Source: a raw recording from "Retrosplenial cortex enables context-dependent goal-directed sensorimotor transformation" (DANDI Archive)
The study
Thirsty head-fixed mice lick for water within 1 s of a 3 ms deflection of one whisker, rewarded only during one of two background noises, which alternate every 20 trials. Licking after a 10 ms tone is always rewarded. The authors ask how context changes the flow of cortical activity from sensation to movement.

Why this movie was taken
One of many widefield recordings of calcium-indicator and calcium-insensitive control mice; not chosen for its content. Awake male, left dorsal cortex through the cleared skull. GCaMP6f in layer 2/3 excitatory neurons (line inferred): brighter means more population calcium, but blood volume also alters brightness (no haemodynamic correction) and cells are not resolved. One dF/F panel, minus each pixel's 25th percentile, black -2.6% to white +4.6%. Anterior right, lateral up, midline along the bottom; top right corner is outside the brain. Approximate positions (x from left, y from top, %): whisker S1 (36,42), whisker S2 (34,26), tongue/jaw M1 (74,52), whisker M1/M2 (70,81), retrosplenial (43,90). Pixels 27.8 µm; 0.15 s per frame (15 raw frames averaged), 0-29.85 s. Pink noise (whisker rewarded): whisker deflection 2.9 s, first lick ~3.2 s, water; no-stimulus trial 19.7 s, first lick ~20.3 s, no water. Other movements are not listed.

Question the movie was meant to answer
Does cortical fluorescence change around the whisker stimulus, licking and the no-stimulus trial, and where and when?

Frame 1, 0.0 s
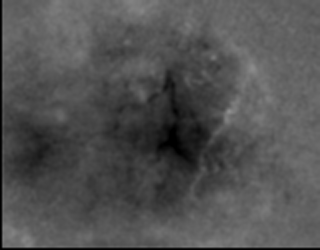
The layer 2/3 excitatory neurons across this mouse's left dorsal cortex are in a low-activity state, about 2.9 s before the whisker is deflected. When these cells fire, calcium enters and GCaMP6f brightens, so each pixel reports the summed activity of many cell bodies and processes. From other work, a whisker deflection reaches whisker S1 and S2 through brainstem and thalamus, then spreads to whisker motor cortex. Licking engages tongue/jaw motor cortex, and reward and body movement recruit wider areas. In this pink-noise block a lick after the deflection earns water, so the experiment asks how context lets a brief touch become a movement. The later no-stimulus trial shows what licking looks like without touch.

For now neither whisker S1 and S2 nor tongue/jaw motor cortex stands out as an active focus. Most of the cortex sits near its 25th-percentile baseline, while the territory between whisker S1 and the frontal motor areas, and a posterior patch probably in visual cortex, lie below it. Quieter neurons could explain this, but the darkest part follows branching vessels, so more light-absorbing blood probably contributes. The thin bright line beside frontal cortex also looks vascular, from altered vessel calibre or slight brain movement. One frame cannot separate these causes.

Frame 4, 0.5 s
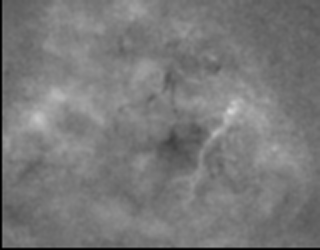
Spontaneous activity is probably rising through much of the left dorsal cortex, well before the whisker is deflected. The posterior cortex leads: an arc of tissue, probably visual and neighbouring association areas, brightens within 0.15 s, and its strongest focus then shifts posteriorly and medially as the formerly dark visual patch recovers. A patch near retrosplenial cortex brightens at about 0.3 s and has largely faded by 0.5 s. Such brief, patchy rises suit bursts of layer 2/3 firing, since in other work blood-volume responses take about a second to appear (PMC8285666). Shifting arousal, or an unlisted movement such as whisking, could drive them. Whisker S1 climbs as much as most regions, by about 2.3% of baseline in 0.45 s, and S2 by about half that, with no deflection. A rise in whisker S1 alone is therefore not a sign of touch.

Part of the general rise is probably vascular: the dark branches between whisker S1 and frontal cortex fade while the frontal vessel line brightens, as expected if absorption by blood falls or the brain shifts slightly. The earlier low state was therefore a passing trough, not a stable pre-stimulus baseline.

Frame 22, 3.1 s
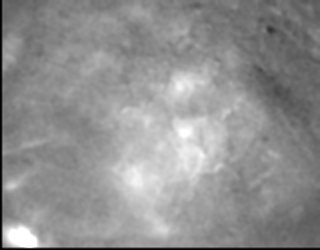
The deflection first excites whisker S1 and S2 together, and sensorimotor cortex then becomes strongly active close to the first lick. At 3.0 s, the first frame wholly after the deflection, layer 2/3 neurons brighten by about 0.9% in two foci at whisker S2 and S1, and more weakly across medial cortex, while posterior cortex does not follow. No earlier frame shows both areas rising together above their surroundings, and in other work a whisker deflection evokes just this focal pair before motor areas follow (PMC8285666). It is therefore probably the touch response.

By 3.1 s whisker S1 and S2 are already fading, and calcium has risen in separate foci: one beside tongue/jaw S1, others in probable forelimb and hindlimb or trunk territory. Tongue/jaw motor cortex rises less. Touch is probably passing into lick preparation and a postural or limb movement, with sensory feedback. The saturated posterior-midline spot and new streaks outside the brain show tissue shift, which in calcium-insensitive mice brightens medial cortex just as abruptly; the compact separate foci, rather than the speed, point to neurons.

Before the stimulus, the posterior visual/association burst grew into an arc by 0.9–1.4 s and largely subsided by 2.2 s, while the central trough filled in: ongoing activity, independent of the task stimulus.

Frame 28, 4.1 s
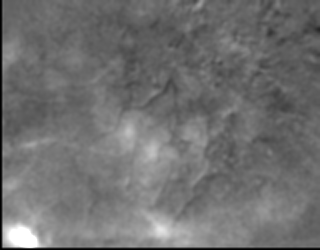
Sensorimotor cortex reaches a brief, intense peak just after licking begins, then quietens within about half a second. The foci between whisker S1 and the frontal motor areas merge and saturate at 3.5 s, about 0.3 s after the first lick, in what is probably forelimb sensorimotor cortex. Tongue/jaw motor cortex peaks with them, about 1.2% above its pre-touch level, as expected if it helps drive the tongue and jaw. The lateral focus beside tongue/jaw S1 is already fading, and whisker S1 and S2 have dropped below their pre-touch levels, so the touch response was brief. Because limb territory outshines tongue/jaw cortex, body movement accompanying the lick and its sensory feedback probably contribute, but no limb movement is documented.

By 3.8 s the peak has collapsed, fast enough for layer 2/3 firing to have dropped and GCaMP6f to release its calcium. Smaller foci near medial whisker S1 and the probable hindlimb or trunk territory stand out by 3.9–4.1 s, perhaps reflecting a later movement.

Dark vessels emerge about a second after the touch, suggesting that activity-driven blood inflow now adds to the dimming. Their paired bright edges and the frontal mottling also implicate brain movement.

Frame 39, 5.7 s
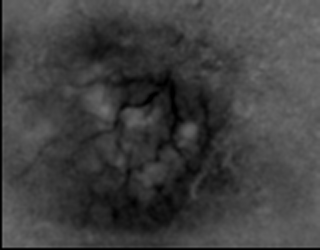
A second burst of layer 2/3 activity sweeps through sensorimotor cortex, and blood inflow then probably overtakes the calcium signal. At 4.8 s the neurons brighten medial to whisker S1, in probable hindlimb or trunk territory. By 5.1 s activity saturates farther forward, in probable forelimb cortex, while tongue/jaw motor cortex rises far less. An arm of activity also passes beside whisker S1 to whisker S2, which climbs as high as it did after the deflection. No whisker stimulus occurs here, so whisking or facial movement could drive that arm, and a postural or limb movement the rest, perhaps during continued licking or drinking; none is documented.

The burst fades by 5.4 s to a small frontal focus, and by 5.7 s much of central cortex falls below baseline. Calcium clearance explains the fading, but the blackened branching vessels point to dilation and more light-absorbing blood, a delayed response to both bursts. Similar but shallower dark cores follow licking in calcium-insensitive mice, so calcium need not fall to produce one, although reduced firing may deepen it. Islands of tissue between vessels stay brighter, perhaps from residual calcium. The posterior-midline spot and frontal mottling have gone, suggesting that brain movement has settled.

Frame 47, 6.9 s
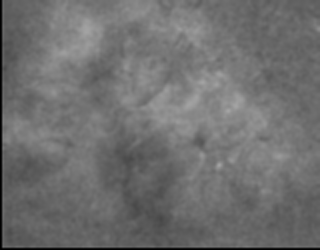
The cortex passes through the bottom of its post-burst trough and then recovers quickly. Until about 6.2 s the dimming deepens and spreads into posterior, probably visual, cortex, while the brighter islands between vessels fade, consistent with leftover calcium clearing. Much of the cortex then brightens sharply within about 0.3 s. Blood usually drains more slowly than that, so resumed layer 2/3 firing probably drives much of the rebound. Reduced firing may therefore have shaped the trough more than my last note implied, although the thinning dark branches show that blood absorption is falling too.

Recovery is uneven. Lateral frontal cortex near tongue/jaw motor cortex and a posterior-lateral area, perhaps auditory or temporal association cortex, rise first, with no touch-like focus in whisker S1. Renewed orofacial movement or a shift in arousal could explain this. Medial sensorimotor cortex, near the earlier bursts, stays dimmer at 6.9 s, perhaps because its extra blood is still clearing or its neurons remain quieter.

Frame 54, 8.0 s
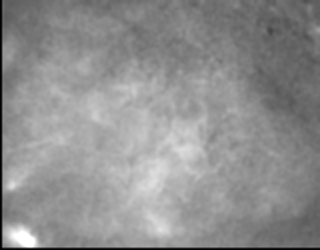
Layer 2/3 activity returns in stages, then medial sensorimotor cortex is abruptly recruited, probably by a new body movement. Posterior cortex, likely visual and association areas, leads at 7.0–7.2 s, while medial sensorimotor cortex stays dim within a rounded boundary. As its vessel branches blur into this more uniform patch, reduced firing in that territory, or blood in its fine capillaries, explains the dimness better than large vessels alone. By 7.5 s activity also rises just anterior to whisker S1, and at 7.8 s it is prominent near whisker S1 itself. Without a deflection, this may reflect whisking or a shift in arousal.

Between 7.8 and 8.0 s the formerly dim territory, probably limb and trunk cortex, brightens in several foci reaching toward the midline, resembling the earlier bursts. The posterior-midline spot and mottling outside the brain return in the same frame, so the tissue has shifted, which supports body movement. Because such a shift abruptly brightens medial cortex even in calcium-insensitive mice, the speed of this rise does not itself prove firing; the uneven limb foci are the better evidence.

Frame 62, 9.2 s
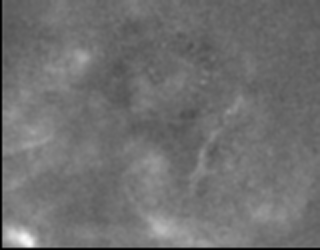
The third burst narrows from widespread activity to sustained firing in medial sensorimotor cortex, then ends. By 8.4 s most surrounding cortex has dimmed, but a compact patch in probable forelimb and hindlimb territory stays bright until 8.7 s. GCaMP6f would be expected to fade noticeably over that time, so its layer 2/3 neurons probably keep firing, perhaps during a prolonged limb or postural movement. The patch shrinks to its posterior part by 9.0 s and is nearly gone by 9.2 s.

A posterior-lateral focus, perhaps auditory or temporal association cortex, stands out from 8.4 s and weakens later. Whisker S1 brightens only slightly around 8.6 s, so touch-like recruitment remains unlikely.

Unlike after the second burst, no strongly darkened vessel tree has appeared, while the frontal vessel line returns. The posterior-midline spot, which jumped up at the burst's onset, dims but stays raised after the mottling outside the brain settles. The brain therefore probably remains slightly displaced, as it might in a held posture.

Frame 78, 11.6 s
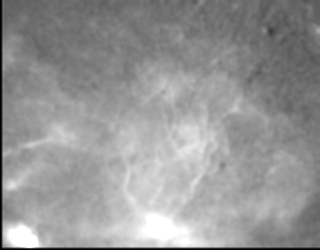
Spontaneous layer 2/3 activity passes from posterior to frontal and sensorimotor cortex, then back, with no stimulus delivered. Posterior-lateral areas, perhaps auditory or temporal association cortex, lead at 9.6–9.9 s while medial sensorimotor cortex briefly dims. By 10.4 s frontal and sensorimotor cortex has risen together within a sharp border and posterior cortex has fallen. Medial posterior cortex then brightens at 10.8 s, and the dark, probably visual, patch lateral to it turns bright by 11.1 s, with no new tissue shift, so firing is the likelier cause. Shifting arousal could drive this exchange.

The slower frontal rise is probably partly vascular: the vessel tree that darkened after the second burst now stands out bright, as if its vessels hold less blood than at baseline. Calcium-insensitive mice can show a similar bright tree.

By 11.6 s probable limb cortex intensifies, while tongue/jaw motor cortex lags. A saturated midline focus flares where vessels converge beside retrosplenial cortex, together with the posterior-midline spot and renewed mottling outside the brain. The same kind of flare accompanies licking in calcium-insensitive mice, so it probably reflects body movement shifting tissue rather than retrosplenial firing.

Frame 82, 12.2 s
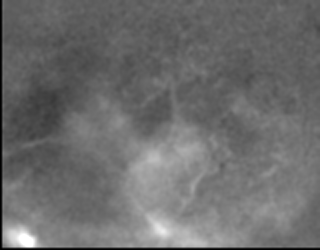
The fourth burst contracts as the third did: layer 2/3 firing falls across most of the cortex but persists in medial sensorimotor territory. A lateral focus, probably orofacial sensorimotor cortex, peaks briefly at 11.7 s as the broad brightening starts to fade. By 12.0 s posterior and lateral areas have dimmed, while probable limb and trunk cortex keeps a compact bright patch. That patch weakens only by 12.2 s, so its neurons probably continue firing longer, perhaps during a limb or postural movement.

Tissue around and just medial to whisker S1 also stays modestly bright, between a darkening posterior area and a dark gap separating it from limb cortex. With no deflection, whisking or residual calcium is likelier than touch.

GCaMP6f decay can explain this fast dimming; no darkened vessel tree yet points to a blood-dominated trough. The midline flare where vessels converge shrinks as mottling outside the brain subsides, which fits tissue movement rather than retrosplenial firing.

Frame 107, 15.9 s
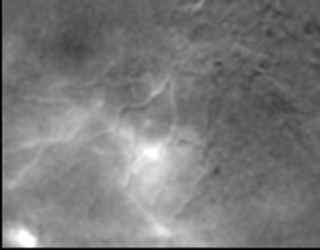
After the fourth burst, layer 2/3 activity returns to a low-amplitude exchange between posterior and sensorimotor cortex, until a fifth burst interrupts it. Limb cortex first brightens once more at 12.3–12.5 s, just as the posterior-midline spot drops, so its neurons probably fire again while the tissue partly settles. At 12.8 s that patch has shrunk to a small remnant and the territory between whisker S1 and frontal cortex dims diffusely; with no dark vessel tree, reduced firing or capillary blood could explain this. Posterior, probably visual and association, cortex brightens at 13.3 s, then darkens by 14.7 s as whisker S1's anterior border and probable orofacial cortex rise, and recovers by 15.3 s. Such patchy reversals suggest shifting arousal or small facial movements, not touch.

Between 15.3 and 15.9 s probable hindlimb or trunk cortex saturates and a band posterior and medial to whisker S1 strengthens, while tongue/jaw motor cortex stays dim. This favours another limb or postural movement over licking. Bright-dark vessel edges and mottling over frontal cortex show tissue shift, which probably distorts the signal but does not readily explain so compact a limb focus.

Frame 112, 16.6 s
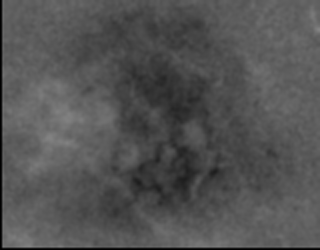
The fifth burst recruits more of limb cortex, then ends in a trough where blood inflow probably outlasts the calcium signal. By 16.1 s layer 2/3 activity strengthens in probable hindlimb or trunk cortex and extends forward into probable forelimb cortex, even though the mottling and the saturated posterior-midline spot have gone. The limb focus is therefore mainly neural, not tissue shift, and probably reflects a limb or postural movement.

Fluorescence falls steadily from 16.2 to 16.5 s, as expected if firing stops and calcium clears. At 16.6 s the limb territory abruptly drops below baseline and dark branches separate brighter islands of tissue, as after the second burst. Their location and delay, about 0.6 s after the burst's peak, fit activity-driven vessel dilation. Reduced firing may add to the drop, but its speed does not show this: calcium-insensitive mice darken as abruptly when a lick-related movement ends.

Cortex just posterior to whisker S1 stays modestly bright, so probable visual and association neurons seem less suppressed.

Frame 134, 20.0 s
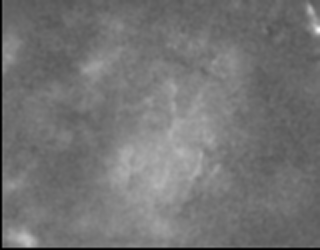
Limb sensorimotor cortex passes from a blood-dominated trough into new activity about 0.3 s before the first lick of the no-stimulus trial. The vessel tree blackens by 16.8 s, about 0.8 s after the fifth burst's peak, as expected if activity has dilated the vessels. Lateral territory recovers by 17.7 s, but probable limb and trunk cortex stays dim past 18.3 s, suggesting slow blood clearance, prolonged quiet, or both.

Meanwhile posterior-lateral cortex, at the listed auditory area and in visual association cortex, brightens to a peak at 18.0 s and has faded by 18.6 s. As it fades, a compact focus lights up beside tongue/jaw S1, strongest at about 18.5 s, over a second before the trial, so a small orofacial movement or sensation is possible. By 19.4 s posterior cortex lies below its surroundings and central sensorimotor cortex rises, repeating the earlier posterior-to-frontal exchange before the trial starts at 19.7 s.

By 20.0 s medial limb cortex is broadly bright, while tongue/jaw motor cortex stays dim and whisker S1 only modest. No touch occurred, so preparatory body movement is likely. However, bright vessel branches suggest reduced blood absorption, and the midline spot and streak outside the brain suggest tissue shift.

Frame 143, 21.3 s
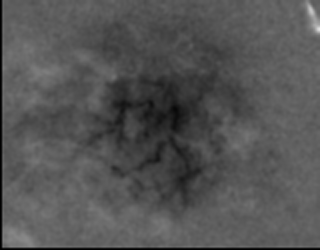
Medial sensorimotor cortex fires a strong burst around the unrewarded lick, then gives way to a blood-dominated trough. Probable hindlimb or trunk cortex saturates by 20.1 s, before the first lick at about 20.3 s, and activity reaches probable forelimb cortex and whisker S1's border by 20.4 s. Neither touch nor water is therefore needed; body movement preparing or accompanying the lick is likely. A small focus near whisker S2, already faint at 20.0 s, peaks too, perhaps reflecting self-generated whisking or facial movement.

As limb cortex fades from 20.7 s, a small patch at tongue/jaw motor cortex stands out modestly and persists, while lateral frontal cortex around it stays dim. This timing fits continued licking, which is not documented.

By 21.3 s branching vessels blacken across the active territory, about a second after the peak, as expected from activity-driven dilation. One branch seems to turn from bright to dark within 0.3 s, so falling calcium alone cannot explain the trough, although reduced firing or slight tissue shift may contribute.

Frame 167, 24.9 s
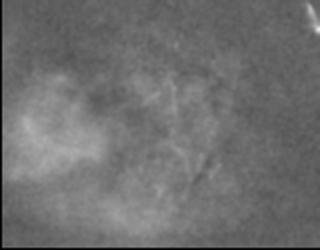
Much of the cortex dims deeply after the unrewarded lick, probably from blood inflow together with quieter layer 2/3 neurons, then returns to its drifting spontaneous pattern. By 21.9 s the trough saturates from limb territory into posterior, probably visual, cortex, which took little part in the burst. By 22.5 s most of it has lifted, leaving a dim band just medial to whisker S1. Calcium-insensitive mice also show dark cores after licking, so blood and movement account for part of this trough; its greater depth, and a rapid recovery spread over more of the cortex than in those mice, suggest reduced and then resumed firing as well.

Patches then brighten in turn: posterior cortex and probable orofacial cortex by 23.1 s, a narrower orofacial focus at 23.7 s, and probable limb cortex at 24.0 s, weakening by 24.3 s. By 24.9 s visual cortex and a medial strip near retrosplenial cortex dominate, while whisker S1 and tongue/jaw motor cortex stay dim. Shifting arousal or small facial movements could drive this. The formerly black branches now look slightly bright, probably because they hold less blood, although a paired bright-dark edge near forelimb cortex also indicates slight tissue shift.

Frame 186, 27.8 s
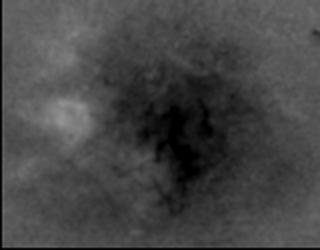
Limb sensorimotor cortex fires another strong burst, with no listed stimulus or lick, then falls into a trough that probably combines neural quiet and blood inflow. The spontaneous drift precedes it: posterior, probably visual, cortex fades by 25.4 s as orofacial and limb territories rise modestly. By 26.4 s layer 2/3 activity strengthens broadly across limb cortex, and by 26.9 s it saturates in probable forelimb cortex and reaches probable hindlimb or trunk cortex. Whisker S1 and tongue/jaw motor cortex rise little, so an unlisted limb or postural movement is likely. Mottling and the posterior-midline spot suggest tissue shift too.

At 27.3 s only the hindlimb or trunk focus persists, while vessels in front of whisker S1 still look bright. By 27.8 s branches blacken most where the forelimb burst peaked 0.9 s earlier, as activity-driven dilation predicts; the later-firing posterior part stays less dark, perhaps from residual calcium. Cortex posterior to whisker S1 remains active.

Since similar bursts occur without a listed task event, those around licking cannot be assigned to the task alone.

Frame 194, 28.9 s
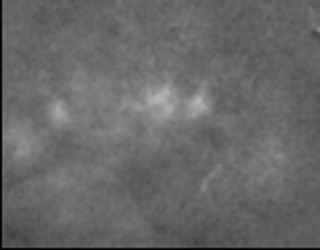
Layer 2/3 activity probably falls quiet across much of the cortex, then returns abruptly in lateral and posterior areas. By 28.2 s the islands between vessels darken until most limb territory saturates below baseline. Probable hindlimb or trunk cortex dims too, as expected if its residual calcium clears. The posterior focus, likely visual or association cortex, fades by 28.4 s, suggesting that the quiet spreads beyond the tissue that burst, as after the unrewarded lick.

The trough begins lifting at 28.5 s near whisker S1, on its posterior-lateral side, and most of it disappears by 28.8 s. In calcium-insensitive mice such fast rebounds cover much less of the cortex, so blood drainage alone is unlikely and resumed firing probably drives much of it. Activity returns along a band from posterior cortex to just anterior to whisker S1, then concentrates by 28.9 s into three foci: one in posterior, probably visual or association, cortex, one anterior to whisker S1 in probable orofacial cortex, and one beside tongue/jaw S1. With no listed stimulus or lick, small facial movements or shifting arousal could drive them. Medial limb cortex only returns near baseline, perhaps because its extra blood is still clearing.

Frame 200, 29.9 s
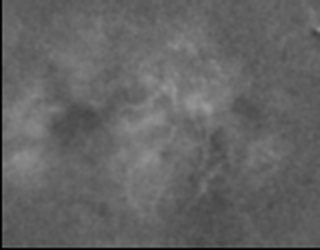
An eighth prominent burst begins in one small sensory territory and spreads outward, unlike the earlier limb-centred bursts. Of the foci at 28.9 s, the one just anterior to whisker S1, probably in orofacial sensory cortex, intensifies and saturates by 29.3 s, while a frontal patch at the anterolateral motor area, which other work links to lick planning (PMC8285666), brightens modestly. Facial movement or self-touch could engage both, but neither is documented.

At 29.4 s the focus collapses, consistent with firing dropping and GCaMP6f releasing calcium, while weaker activity spreads across most of the cortex. By 29.6 s it forms a wedge reaching medially into probable limb and trunk territory, then fades. By 29.9 s a patch posterior to whisker S1 falls below baseline; without a clear vessel pattern, local quiet is likelier than blood alone.

With no listed task event, this again shows that strong sensorimotor activity is not specific to whisker stimulation or licking.

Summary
Layer 2/3 excitatory neurons brighten GCaMP6f when firing brings calcium in, while blood absorption darkens the same signal. In this mouse, low-amplitude activity drifts between posterior, probably visual and association, cortex and sensorimotor cortex. The whisker deflection adds a brief paired response in whisker S1 and S2 at 3.0 s. About eight bursts interrupt the drift. Seven centre on probable limb and trunk sensorimotor cortex: 3.1–3.5 s, around rewarded licking; 4.8–5.1 s; 7.8–9.0 s; 11.6–12.5 s; 15.3–16.2 s; 20.0–20.4 s, around the unrewarded lick; and 26.4–26.9 s. The last, at 29.3 s, begins just anterior to whisker S1, probably in orofacial cortex.

After four bursts (troughs at 5.7–6.2, 16.6–17.2, 21.3–21.9 and 27.8–28.4 s), the active territory falls below baseline and its vessels darken, probably from activity-driven dilation combined with reduced firing. Calcium-insensitive mice of the study show shallower dark cores after licking, and abrupt medial brightening when tissue shifts, so neither darkening nor speed alone reports neurons. Compact, fast limb foci are stronger evidence. Body movement is the likeliest common driver, but apart from licking none is documented.

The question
Yes for where and when, only partly for why. Whisker S1 and S2 rise together by about 0.9% at 3.0 s, 0.1–0.25 s after the deflection, and fall below their earlier levels by 3.5 s. No other frame shows so clear a paired rise. Limb and trunk sensorimotor cortex follows at 3.1–3.5 s, and tongue/jaw motor cortex reaches its highest level of the clip at 3.5 s, about 1.2% above its pre-touch level. In the no-stimulus trial limb cortex rises from 20.0 s, before the first lick, and spreads forward by 20.4 s; tongue/jaw motor cortex rises less, and whisker S1 and S2 also brighten without touch. Darkened troughs follow at 5.7 s, after a second burst, and at 21.3 s. Similar limb bursts at 7.8, 11.6, 15.3 and 26.9 s have no listed task event, so the cause of the licking-related bursts is unresolved. One trial of each type in one context, 0.15 s averaging, uncorrected blood signals and unmeasured movement leave the spread from touch to licking, and any effect of context, untested.

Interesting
1. Vessel darkening follows some bursts but not others: branches are black at 5.7 and 21.3 s, yet slightly bright at 12.2 s. The deep troughs come after the posterior-midline spot, a sign of tissue shift, has fallen; it stays raised from 8.0 to 15.9 s, when no dark tree forms. Troughs may therefore follow the end of a movement or posture. The pattern is clear, its cause uncertain. Interleaved reflectance imaging with body video could test it.

2. Some troughs reach posterior cortex outside the main burst, then lift quickly (6.2–6.5 and 28.5–28.8 s are fastest). Rises above 1% in 0.3 s cover about 65% and 57% of the sampled field, against at most about 22% in two calcium-insensitive recordings. Bursts may be followed by widespread neural quiet and then resumed firing. Moderately confident; different mice and movements are being compared. Haemodynamic correction with simultaneous electrode recordings in posterior and limb cortex would test it.

3. Posterior and sensorimotor cortex repeatedly alternate without stimuli (9.6–11.1, 13.3–15.3 and 18.0–19.4 s). During the last, a small focus beside tongue/jaw S1 lights up at about 18.5 s, before the no-stimulus trial. Arousal or facial movement could drive this and might bias licking. Moderately confident about the pattern, low about its role. Pupil, face and limb video across many trials could test whether it predicts unrewarded licks.

